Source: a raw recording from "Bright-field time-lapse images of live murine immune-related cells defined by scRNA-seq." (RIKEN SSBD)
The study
The depositors filmed single live mouse cells without labels, then isolated each with an automated cell picker and assigned its type by single-cell RNA sequencing. One set covers three cell lines (T cell, leukemia, hematopoietic progenitor); the other, which includes this file, covers primary peripheral blood mononuclear cells (CD4+ T, CD8+ T and B cells).

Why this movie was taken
It is one of many single-cell recordings pairing live appearance with a sequencing-defined type; it was not chosen for any event and may be uneventful. This cell was typed as a primary B cell. No treatment, stimulus or control is recorded; medium, temperature and substrate are unknown. Imaging is greyscale transmitted light on a Nikon Ti2-E, 20x objective, one focal plane. Brightness is optical contrast that depends on focus, not a reporter. There are 30 frames, 1 min apart, 0 to 29 min. The 32 x 32 µm crop appears re-centred on the cell in each frame (inferred), so travel across the dish cannot be read. Frames were enlarged 4x (0.08 µm per pixel as shown; original 0.32 µm), so fine detail is limited. Contrast is fixed; no frames were dropped or averaged.

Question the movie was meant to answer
What do the outline, size and internal texture of this B cell look like over 29 min, and do they change, and if so how?

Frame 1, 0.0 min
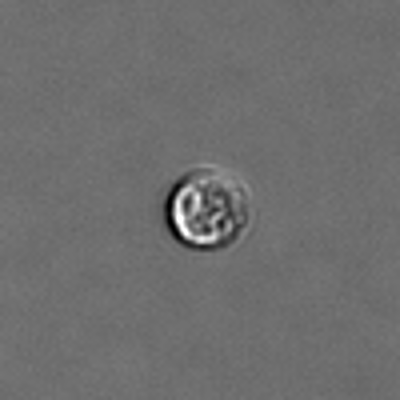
A resting B cell is a small, round lymphocyte in which the nucleus fills most of the volume and leaves only a thin shell of cytoplasm for its few mitochondria and vesicles. Beneath the plasma membrane, cortical actin and myosin, linked to the membrane by ezrin-family proteins, hold the surface under tension. In other work, B cells that meet chemokine or antigen remodel this cortex within minutes, either polarising with a leading edge and a trailing uropod or spreading on the antigen surface. No stimulus is recorded here, so the film asks how steady the outline, size and texture of an unlabelled cell remain over 29 min before sequencing.

At the start this cell is compact and unpolarised. Its outline is almost circular and about 7 µm across, typical of a small, unactivated lymphocyte, and it shows no lamellipodium, uropod or bleb. The smooth, unbroken edge suggests an intact membrane and an evenly tensed cortex, though one frame cannot prove viability. The coarse mottling inside probably combines clumped heterochromatin with organelles packed around the nucleus; without a label these cannot be separated. The fainter edge on one side could be a thin cytoplasmic margin, but uneven illumination or slight defocus would look similar.

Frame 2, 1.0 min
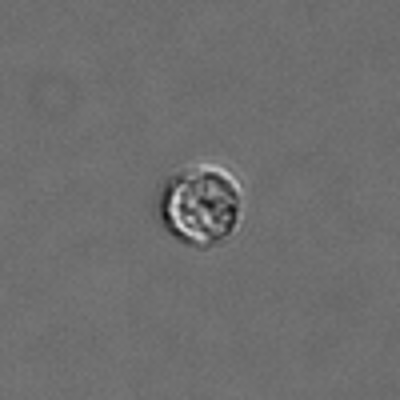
The B cell stays compact and unpolarised, but it is not staying put. The view follows the cell, and the faint background texture has shifted behind it by about 7 µm, roughly one cell diameter. A round cell that covers this distance with no leading edge or uropod is more likely being carried, or rolling on a weak contact, than crawling, although its speed alone would not exclude crawling.

Its contents look quite different after one minute. The looped structure is gone, and the dark and light patches form a new pattern that cannot be matched piece by piece. Such wholesale change is probably the loosely attached cell turning or tilting, or a small focus shift, perhaps with organelles moving too. Chromatin clumps would not be expected to rearrange this much in a minute.

The faint margin has given way to a crisp edge, so it was not a fixed feature. The outline is slightly less circular, with a shallow flattening and a small corner where the rim contrast switches. Slight cortical ruffling could do this, but so could the same tilt. Diameter remains about 6.5 to 7 µm, giving no sign of swelling or spreading.

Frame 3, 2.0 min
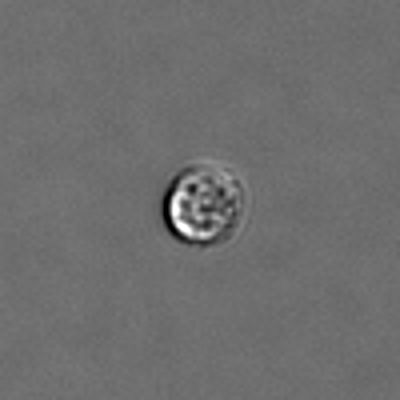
The B cell has returned to a nearly circular outline, so the flattening and small corner of a minute ago were short-lived. A tense cortex would smooth away a small ruffle in this time, but a cell turning as it is carried along would give the same result. It has moved another 8 µm or so in nearly the same direction, again measured against the background. Nothing has grown into a lamellipodium or uropod, and the diameter stays near 6.5 to 7 µm, so the cell is neither polarising nor spreading as it travels.

The interior now shows several separate dark spots around a central bar. Mouse nuclei are known for compact heterochromatin clusters (chromocentres), and some spots could be these, though mitochondria or vesicles over the nucleus could look alike. A central dark patch was also present before, but the rest cannot be matched. The rim contrast has strengthened on one side and faded on the other, where a weak margin shows again. This favours tilt or a focus shift over internal reorganisation, and makes a retracted cytoplasmic fold less convincing.

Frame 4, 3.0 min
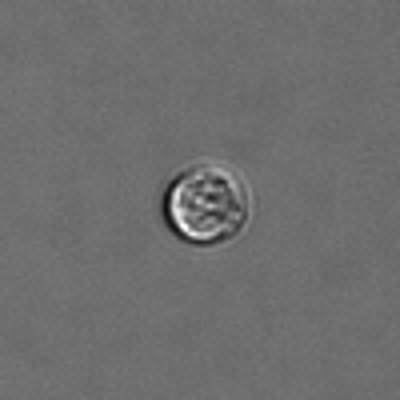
The B cell holds its round, unpolarised shape while its internal pattern changes again, so the cortex still appears to keep the surface evenly tensed. It has now travelled about 24 µm from its starting place in a nearly straight line, judged against the background. Diameter stays near 6.5 to 7 µm, and no protrusion or bleb breaks the outline, so nothing visible is pulling the cell along.

The well-separated dark spots have given way to lower-contrast, irregular patches. Chromocentres would not be expected to disperse within a minute, so the spots either turned or passed out of focus, or were mobile organelles; their identity as chromocentres remains unproven. Turning of the cell or a focus shift is still the simplest explanation. The strongest rim shading stays on the same side as the contents change, so this shading probably reflects optics more than a fixed cell pole.

On the opposite side, a paler pocket now lies between the mottled interior and the outer edge. It could be a wedge of cytoplasm beside an off-centre or indented nucleus, newly brought into view, but one frame cannot distinguish this from defocus.

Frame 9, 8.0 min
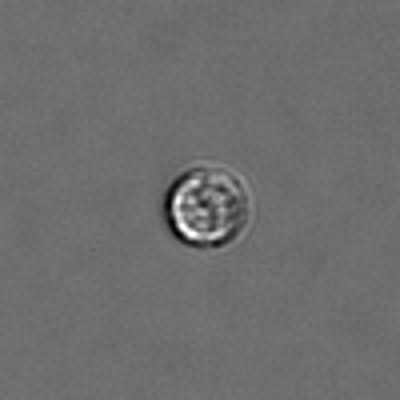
The B cell is still unpolarised after five more minutes, yet it keeps travelling. Measured against the background it has moved about 23 µm since 3 min, some 5 µm per minute, a little slower than in the first three minutes. It is again almost circular and about 6.5 to 7 µm across, so it has neither swollen, shrunk nor spread. Steady travel without a front or rear still fits passive carriage, for example by gentle flow, better than crawling.

The outline was briefly notched around 6 min and angular at 7 min, then smooth by 8 min. Small cortical ruffles relaxing under actomyosin tension could do this. However, the rim shading weakened as the outline became angular and recovered as it rounded, so tilt or a focus shift may account for some or all of it. No bulge persisted or grew into a leading edge or uropod.

The mottled interior has changed again without gaining or losing obvious granularity, as expected if the same nucleus and organelles are seen from another angle or focal level. The pale pocket seen at 3 min is gone, which weakens the idea of a cytoplasmic wedge fixed in place.

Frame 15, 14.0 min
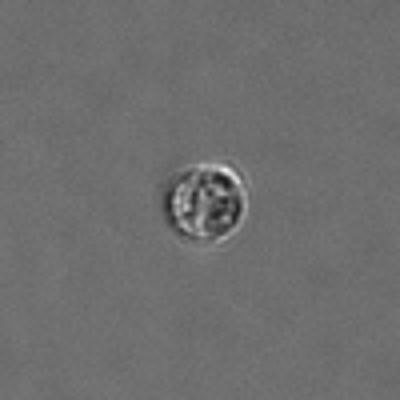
The B cell remains round and unpolarised at 14 min, still about 6.5 to 7 µm across, so the cortex is holding its shape without net swelling, shrinkage or spreading. It has been carried about 37 µm further along the same general line since 8 min. A small notch at the edge at 12 min was gone a minute later, matching the earlier short-lived irregularities, and no bleb or leading edge followed.

From 11 to 14 min the heavy rim shading faded step by step on its usual side, while a bright edge strengthened opposite. The gradual course suggests the cell slowly changing height or tilt, or focus drifting, rather than a membrane change.

The darker patches lie mostly in the half beneath the brightening edge, but the same half has been darker since the start and the imbalance did not grow as the rim changed. A lopsided nucleus or organelle cluster would be expected to shift about in a turning cell, so a shading direction set by the optics is more likely. A pale strip now sets the dark half off. It could be a nuclear fold or cytoplasmic gap, but the individual patches still rearrange every minute, so the strip is not yet an identifiable structure.

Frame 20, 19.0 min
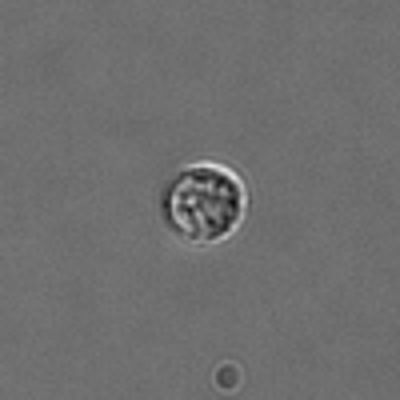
The B cell is still unpolarised while it travels. It remains nearly circular and about 6.5 to 7 µm across, with no lasting change in size or shape, yet it has moved about 37 µm since 14 min, now at some 7.6 µm per minute. A small step in the rim at 17 min and a speck at the edge at 18 min are both gone by 19 min, so neither became a bleb or leading edge.

The pale strip of 14 min was lost by 16 min, which argues against a stable nuclear fold. At 18 min a pale arc partly enclosed the central area, perhaps a nuclear border passing through focus, but it too vanished within a minute. The darker patches near the rim stay mostly beneath the bright edge while their pattern changes. A fixed organelle cluster would be carried around if the cell rolled freely, so this asymmetry is probably largely optical. Other B cells in the dataset also tend to look darker inside on the side opposite their dark rim.

A round body about 2 µm wide now lies about 14 µm from the cell's centre, almost directly in its path. It could be a platelet or debris; nothing shows the B cell releasing it.

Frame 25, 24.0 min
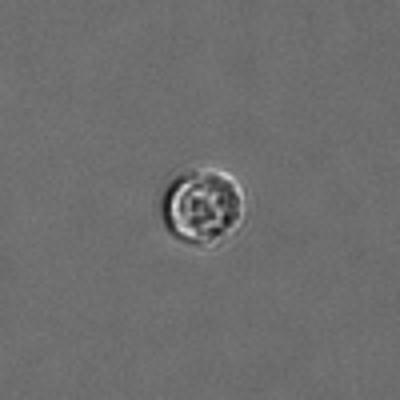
The B cell remains unpolarised at 24 min, with a near-circular body still about 6.5 to 7 µm across, and it is now travelling faster. It moved about 46 µm since 19 min, some 9 µm per minute. A pale cap widened the margin at 22 min but was gone a minute later. At 23 min the edge became uneven beside a cluster of dark patches, and at 24 min a small corner remains there. This could be a slight cortical ruffle or an organelle close to the membrane, but it is not yet a bleb or uropod.

The small round body did not swim or drift past: it kept the same place against the background while the B cell came up to it, passed within about 5 µm centre to centre at 21 min, and left it behind. The body has probably settled on the dish, and its stillness supports the reading that the cell itself moves. The cell passed almost edge to edge without sticking or deforming.

Average wild-type B cells crawl at 7.9 µm per minute inside lymph-node follicles (PMC9627044), so speed does not exclude crawling here. The round shape and straight path still favour carriage by flow or a slope. If the cell rolls as it goes, it could turn nearly half a revolution each minute, but that rotation has not been seen.

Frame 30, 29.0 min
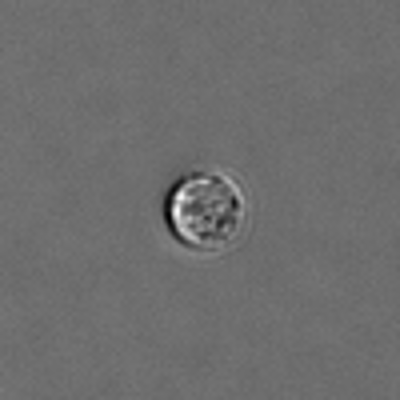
The B cell ends the film as it began in form, a compact, unpolarised lymphocyte about 6.5 µm across, so its cortex has held shape and volume for 29 min without lasting swelling, spreading or protrusion. It does not end where it began: it moved about 55 µm in the last five minutes, its fastest stretch, and about 220 µm overall along a nearly straight path. Faster travel without any new front or rear fits a stronger push from outside, such as flow, better than a change in the cell.

The corner seen at 24 min did not become a bleb or uropod: the nearby edge was still broken at 26 min, but the outline was round at 27 min and is smooth now. A small ruffle relaxing under cortical tension would fit, as would a shift in tilt or focus.

A hooked dark band crossed half the interior at 26 min, perhaps a nuclear fold, but was gone a minute later. At 27 min several bright spots stood out, possibly vesicles or chromatin clumps, then gave way to finer mottling. Such reversals suggest changing views of similar contents, through turning or focus, although organelle movement may contribute. The texture shows no steady trend toward activation or death, but appearance alone cannot prove the cell healthy or quiescent.

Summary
A resting B cell keeps a small, nucleus-filled body round by holding its membrane over a tensed actomyosin cortex, known from other work to remodel within minutes of chemokine or antigen contact. No such remodelling appeared here. From 0 to 29 min the cell stayed nearly circular and about 6.5 to 7 µm across, without a lasting lamellipodium, uropod or bleb. It nevertheless travelled about 220 µm in a nearly straight line, judged against faint background texture behind the re-centred view, at about 5 to 8 µm per minute early and 11 µm per minute in the last five minutes. A round cell on so straight a path was probably carried or rolled by flow or a slope rather than crawling. Its edge was briefly irregular at 1, 6 to 7, 12, 17 and 23 to 26 min, and each time became smooth again, as small ruffles relaxing under tension would, though tilt or focus could look the same. The mottled interior, probably heterochromatin plus organelles, took on a new pattern almost every minute without a steady trend. Rim contrast faded from 11 to 14 min, had a bright opposite edge at 19 min, and resembled its early state by 29 min, which suggests changing height, tilt or focus more than a change in the membrane. At 21 min the cell passed a stationary body about 2 µm wide without sticking.

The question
The movie answers the question clearly for overall outline and size, but only partly for texture. The outline is nearly circular and the diameter about 6.5 to 7 µm throughout; edge irregularities do not last, and differences of a few tenths of a micrometre are too small to read as shrinkage. The texture is mottled throughout, but its pattern changes: a loop at 0 min, separate dark spots at 2 min, a pale strip at 14 min and finer mottling at 29 min. One half stays slightly darker throughout, probably from the optics. One unlabelled focal plane cannot show whether the contents moved, the cell turned or focus shifted. It also cannot establish viability or quiescence.

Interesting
1. The interior pattern is renewed within a minute while the outline persists. Rolling during travel is possible, but the pattern was not kept better in slower minutes, and another B cell in the dataset that stayed in place also renewed its pattern each minute. Turning in place, organelle movement or focus must therefore be considered. Surface beads, a DNA dye, a mitochondrial dye and fast z-stacks would separate these.

2. Edge irregularities vanish within about one to three minutes. They could be cortical ruffles or microvillus clusters that never stabilise without a stimulus. Confidence is low, because contrast often changes with them. Imaging Lifeact and a membrane dye every few seconds, with and without an actin or myosin inhibitor, would test this.

3. The cell covers some 30 cell diameters without polarising. Its mean speed, about 8 µm per minute, matches B cells crawling in follicles (PMC9627044), so speed alone would mislead. Two T cells and another B cell in the dataset moved in much the same direction, which favours flow or a tilted dish, while two other B cells stayed put. The body it passed kept its place against the background, so it was the cell that moved; that the body is settled debris or a platelet is a guess. Uncropped video with inert beads and an actin inhibitor would separate carriage from crawling.

